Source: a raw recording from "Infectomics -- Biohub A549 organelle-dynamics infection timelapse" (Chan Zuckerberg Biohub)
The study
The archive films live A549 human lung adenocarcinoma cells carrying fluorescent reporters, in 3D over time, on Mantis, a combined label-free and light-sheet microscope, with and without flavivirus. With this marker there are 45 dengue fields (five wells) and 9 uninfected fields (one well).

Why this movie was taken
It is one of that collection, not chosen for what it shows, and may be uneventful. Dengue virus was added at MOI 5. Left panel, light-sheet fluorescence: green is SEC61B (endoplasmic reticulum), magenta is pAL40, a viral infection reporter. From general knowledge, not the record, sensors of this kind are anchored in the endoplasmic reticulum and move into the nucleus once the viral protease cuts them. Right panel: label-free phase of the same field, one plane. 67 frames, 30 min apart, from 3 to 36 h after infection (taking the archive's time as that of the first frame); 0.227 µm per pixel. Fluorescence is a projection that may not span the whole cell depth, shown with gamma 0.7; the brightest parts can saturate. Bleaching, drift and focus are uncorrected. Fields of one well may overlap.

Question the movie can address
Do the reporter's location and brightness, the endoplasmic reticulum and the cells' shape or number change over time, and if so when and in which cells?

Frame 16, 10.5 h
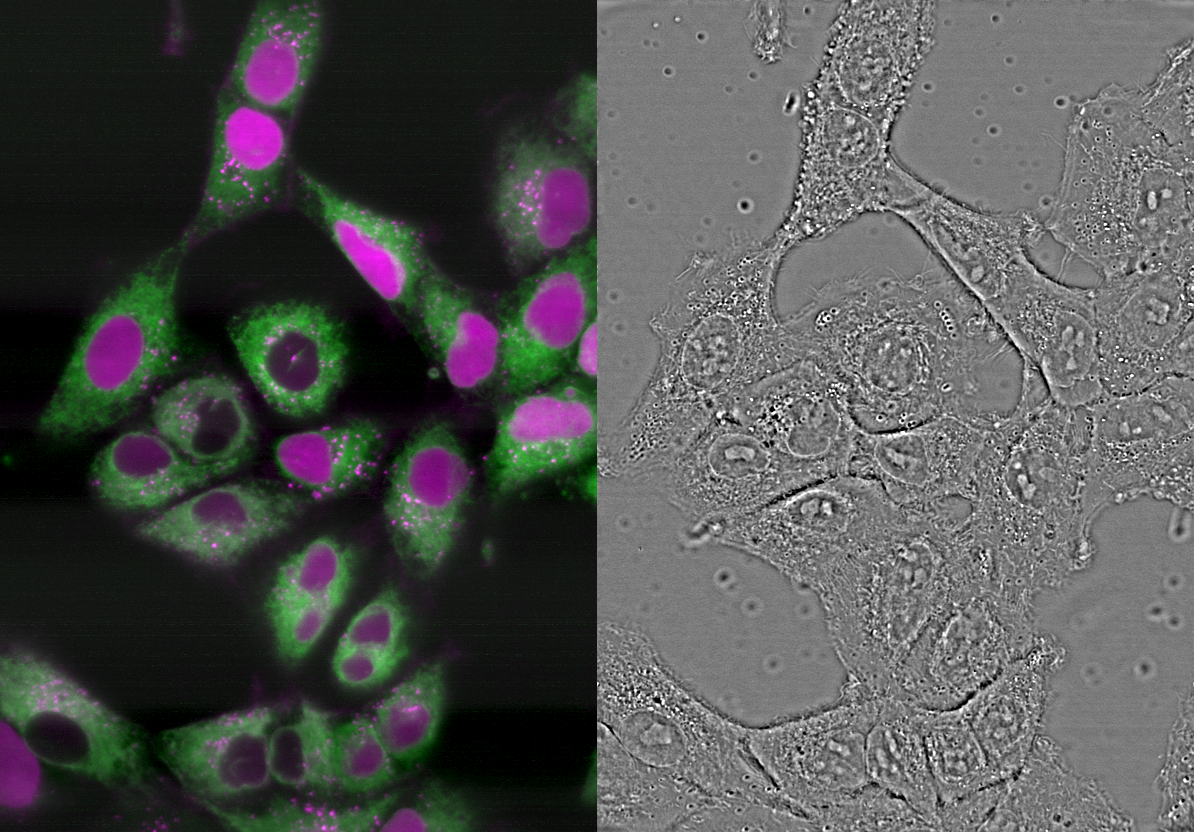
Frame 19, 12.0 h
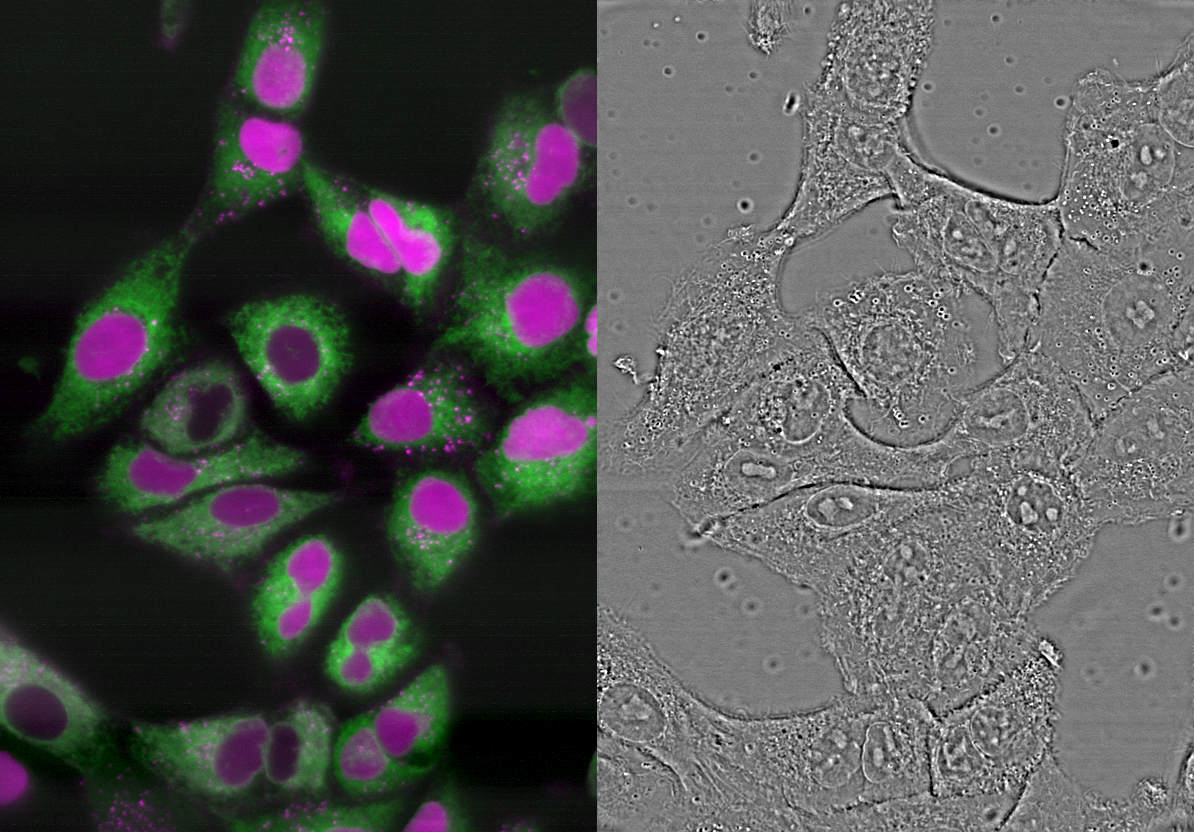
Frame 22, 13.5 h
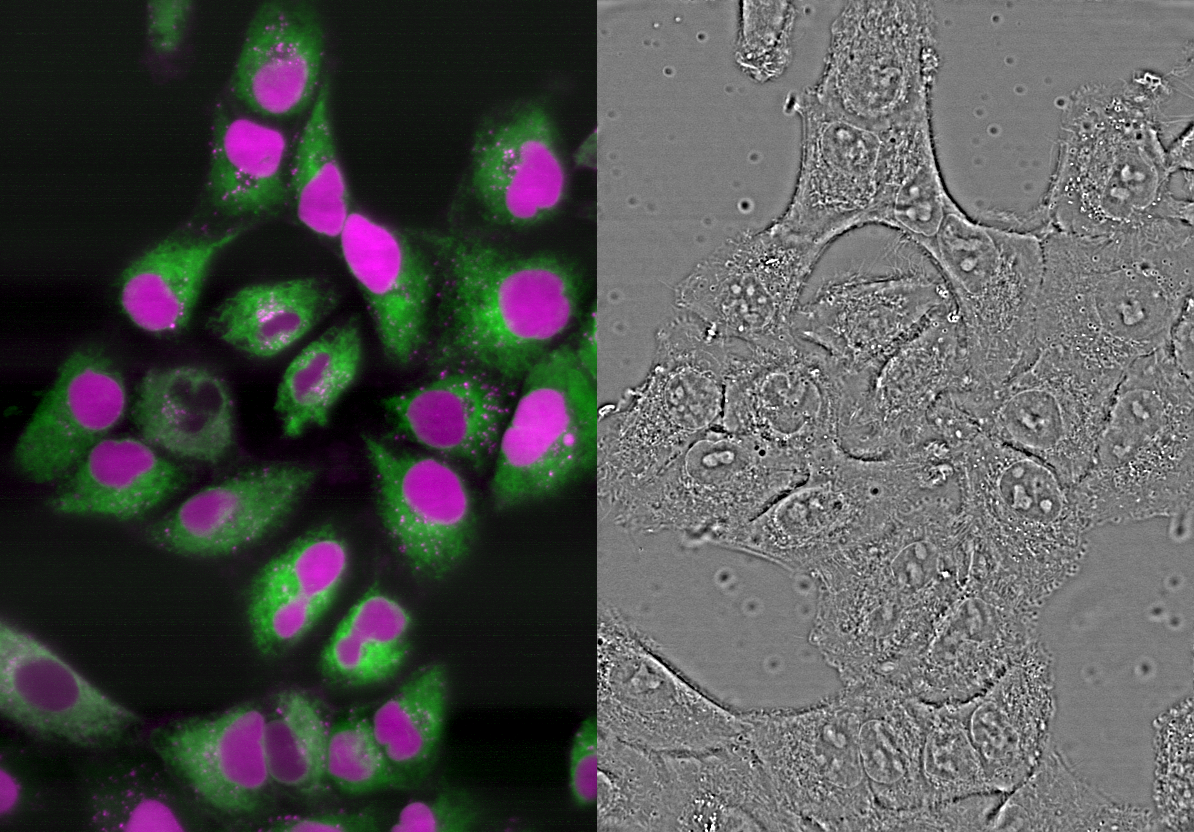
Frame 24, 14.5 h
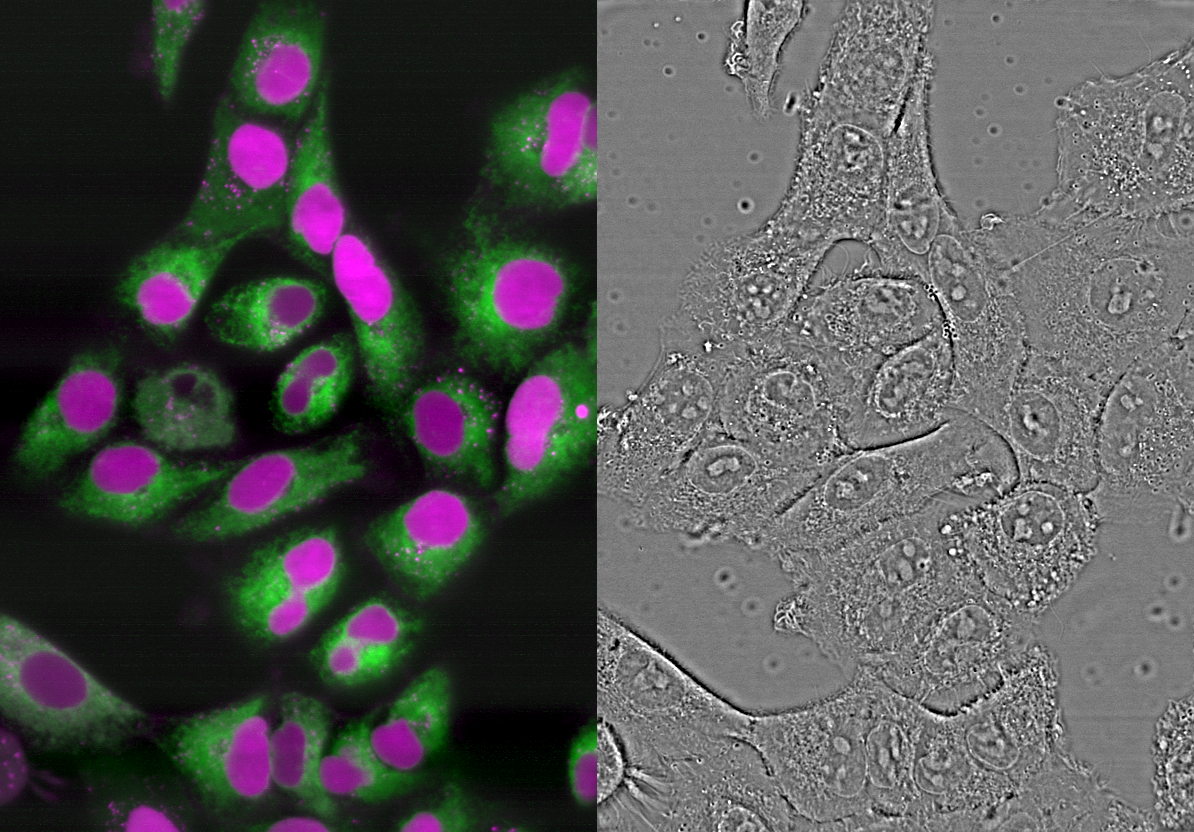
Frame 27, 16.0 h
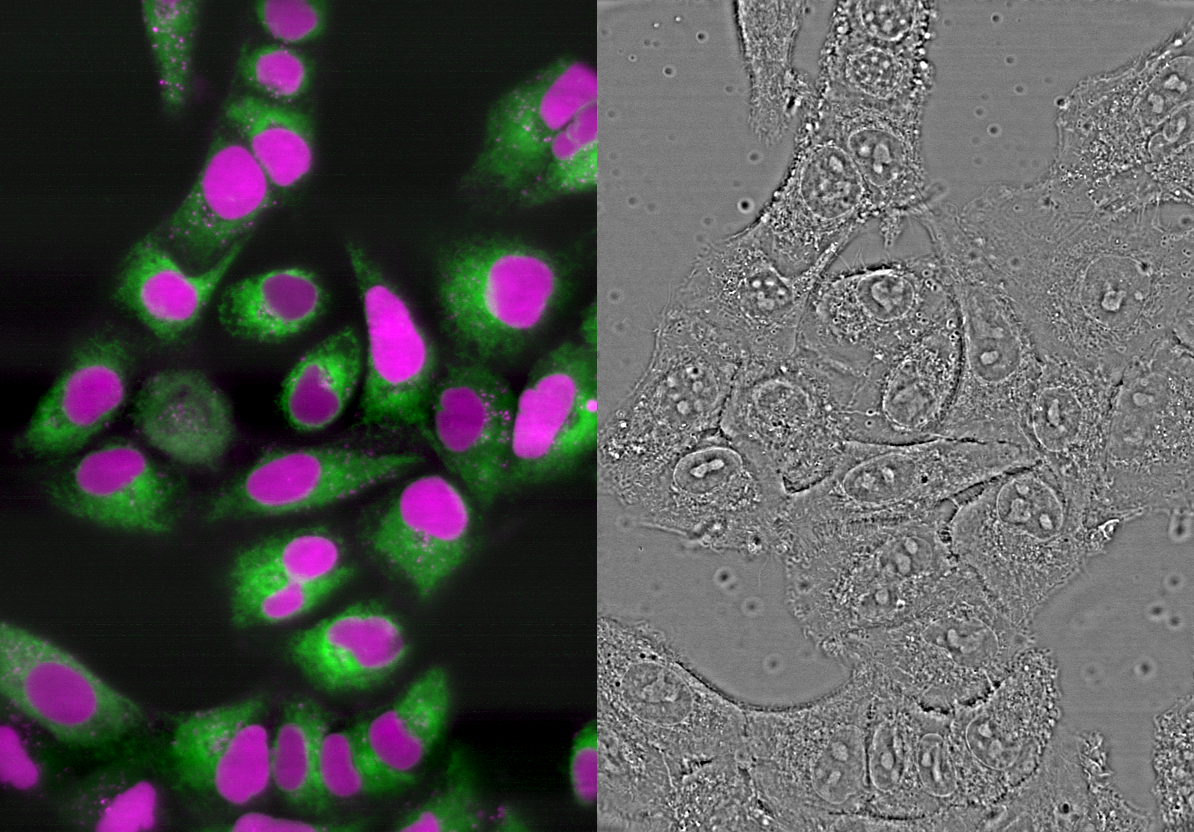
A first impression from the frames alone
An early responder's nuclear pAL40 peaks near 11 h, then falls without mitosis while its neighbours stay bright. At 10.5-11 h this nucleus is among the brighter ones in the cluster. By 12 h, after the cell crawls into open space, it is clearly dimmer; by 17.5-21.5 h it is one of the dimmest, beside nuclei that remain near saturation. The fall starts well before the field-wide dimming after 19.5 h, and I see no rounding. The notes treat nuclear filling as one-way. Inference: the compact nucleus flattened and diluted the projected signal, the sensor pool was exhausted and turned over, or the cell curbed infection and new cleavage.

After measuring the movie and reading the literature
One infected cell's sensor signal fades early
In one dengue-infected cell the infection sensor filled the nucleus by about 11-12 hours and lost a fifth of its brightness by 14-15 hours, a drop seen in none of 57 other tracked nuclei over the same hours; the cause is not established.

The sensor in these cells sits on the endoplasmic reticulum until the dengue protease releases it to the nucleus. The first reader saw one nucleus brighten early and then fade. The fading is real. The cell can be followed through the crowded left cluster and across to the right. Its median nuclear signal climbs from 62 at 8.5 h to 116 at 11-11.5 h, drops to 91 by 13.5-14.5 h, holds near 83-91 until 20 h and reaches about 50 by 32 h. Integrated signal peaks at 12 h, so the fall begins slightly later than described. No rounding appears in phase from 11 to 16.5 h.

Such an early fall is rare. One of 58 tracked nuclei lost more than 10% between 11-12 and 14-15 h: this one, at 0.80. None of 41 tracks in four other infected wells fell at all. The tracker drops abrupt changes, so others may have been missed.

The cause is not established, and two tests went against the simplest account. The cell did not start with little sensor: at 5.5-6 h its perinuclear level was ordinary. And of eight nuclei with as little ER sensor at 11.5 h, the other seven went on gaining.

What is seen is that its ER sensor drained early, lowest of 15 tracks at 9.5 h, and did not return. Nuclear and cytoplasmic sensor fell together, and whole-cell sensor fell 31% from 12 to 15 h while SEC61B changed 3%. Across 64 nuclei less ER sensor went with less later gain (Spearman 0.41; 0.39 without this cell), though not in one of five movies. I therefore favour early drainage without enough replacement, at about 45%. Synthesis and turnover are untested.

The projection could have contributed. Green signal over this nucleus fell from 14 to 3 during the same hours, as if less cytoplasm lay above or below it. Steady nuclear area, matching falls in median and integral and the steady whole-cell SEC61B over 12-15 h argue against this as the whole cause, but SEC61B varied widely afterwards. Only the raw stacks can settle it. A same-row neighbour kept brightening, against shading.

Declining later is common: 47 of 60 long tracks in infected movies ended below 0.8 of their peak, partly after a shared brightness step at 18.5-19 h. But this cell's 22-32 h rate exceeds the medians, so a common decay is not shown.

The nearest paper opened, PMC9640912, reports continuing increase over 20 h. What is left as new is one cell, and a caution about reading sensor brightness as infection level.

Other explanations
1. CHANGE OF CELL THICKNESS OR DEPTH IN THE PROJECTION (about 25%). For: the projection may not span the cell; green signal over this nucleus dropped from 14 to 3 between 12 and 14.5 h, as if less cytoplasm lay above or below it. Loss of overlying pAL40 of the size of the ring change (13 to 6) could account for roughly 7 of the 24 units lost (inference). Against: nuclear area did not grow during the fall (2,658 to 2,618 px), median and integral fell equally, and whole-cell SEC61B was steady from 12 to 15 h. That SEC61B measure is noisy: it dropped to 162k at 16.5 h and rose to 280k at 20 h. Not excluded.

2. CELL-SPECIFIC HOST SHUT-OFF OR FASTER LOSS (about 20%; overlaps the leading explanation). For: ordinary starting pool, fast loss of nuclear and cytoplasmic signal. DENV represses translation in A549. Against: SEC61B did not fall together with pAL40, although it may be long-lived. Untested.

3. THE CELL CURBED INFECTION (about 5%). Predicts uncleaved sensor returning to the ER; the ring stayed at about 4 up to 24 h. This fails only if synthesis had stopped.

4. LIGHT-SHEET BANDS, BLEACHING, GLOBAL DIMMING (about 5%). Rows were stable (y 431 to 417) and a neighbour in rows 415-437 rose. A shared step at 18.5-19 h, also in the uninfected field, and the dimming after it come after the fall.

5. MITOSIS, SWAPPED CELL, DEATH: no sign over the fall.

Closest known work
NEAREST: PMC9640912 (opened, passages read). Same: ER-anchored, NLS-tagged sensor cut by the DENV protease, single-cell time-lapse, translocation from about 8 h, half-maximum about 14 h. Different: U2OS cells, 20 h of imaging, a linear or continuing increase (n=23). The caption of Fig 7C-D suggests average and half-maximum kinetics; figure not seen.

PMC12336820 (opened, passages read). Same sensor family in DENV infection, nuclear signal steadily increasing over a 20 h timespan; no decline found in those passages.

PMC5225315 (opened, passages read). DENV represses host translation, including in A549; single-cell puromycin data in Huh7. A possible mechanism, no sensor.

PMC5697845, PMC7354628 and PMC13392929 appeared in searches and were not opened.

LEFT AS NEW: one nucleus that peaks and falls by a fifth hours before the others. Small, single-cell, cause unknown.

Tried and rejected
- Small starting pool: tested, not supported.
- Low ER sensor as sufficient cause: 7 of 8 such nuclei did not fall.
- One decay rate shared by target and others: not shown; the target is faster over 22-32 h.
- Row-dependent shading: the same-row neighbour rises.
- In-plane flattening: area flat, integral falls. Depth change stays open.
- Leakage to the cytoplasm: cytoplasm falls too.
- Saturation: the target is well below 255.
- The strong correlations of gain with nuclear level (-0.79) and ring/nuclear ratio (0.79) share a term and were not used as evidence.
- Limits: the tracker drops dividing cells and abrupt jumps, so early falls elsewhere may be missed; fields of view hold few long tracks; Voronoi cytoplasm is rough; uninfected nuclei are too dim for a decay estimate.

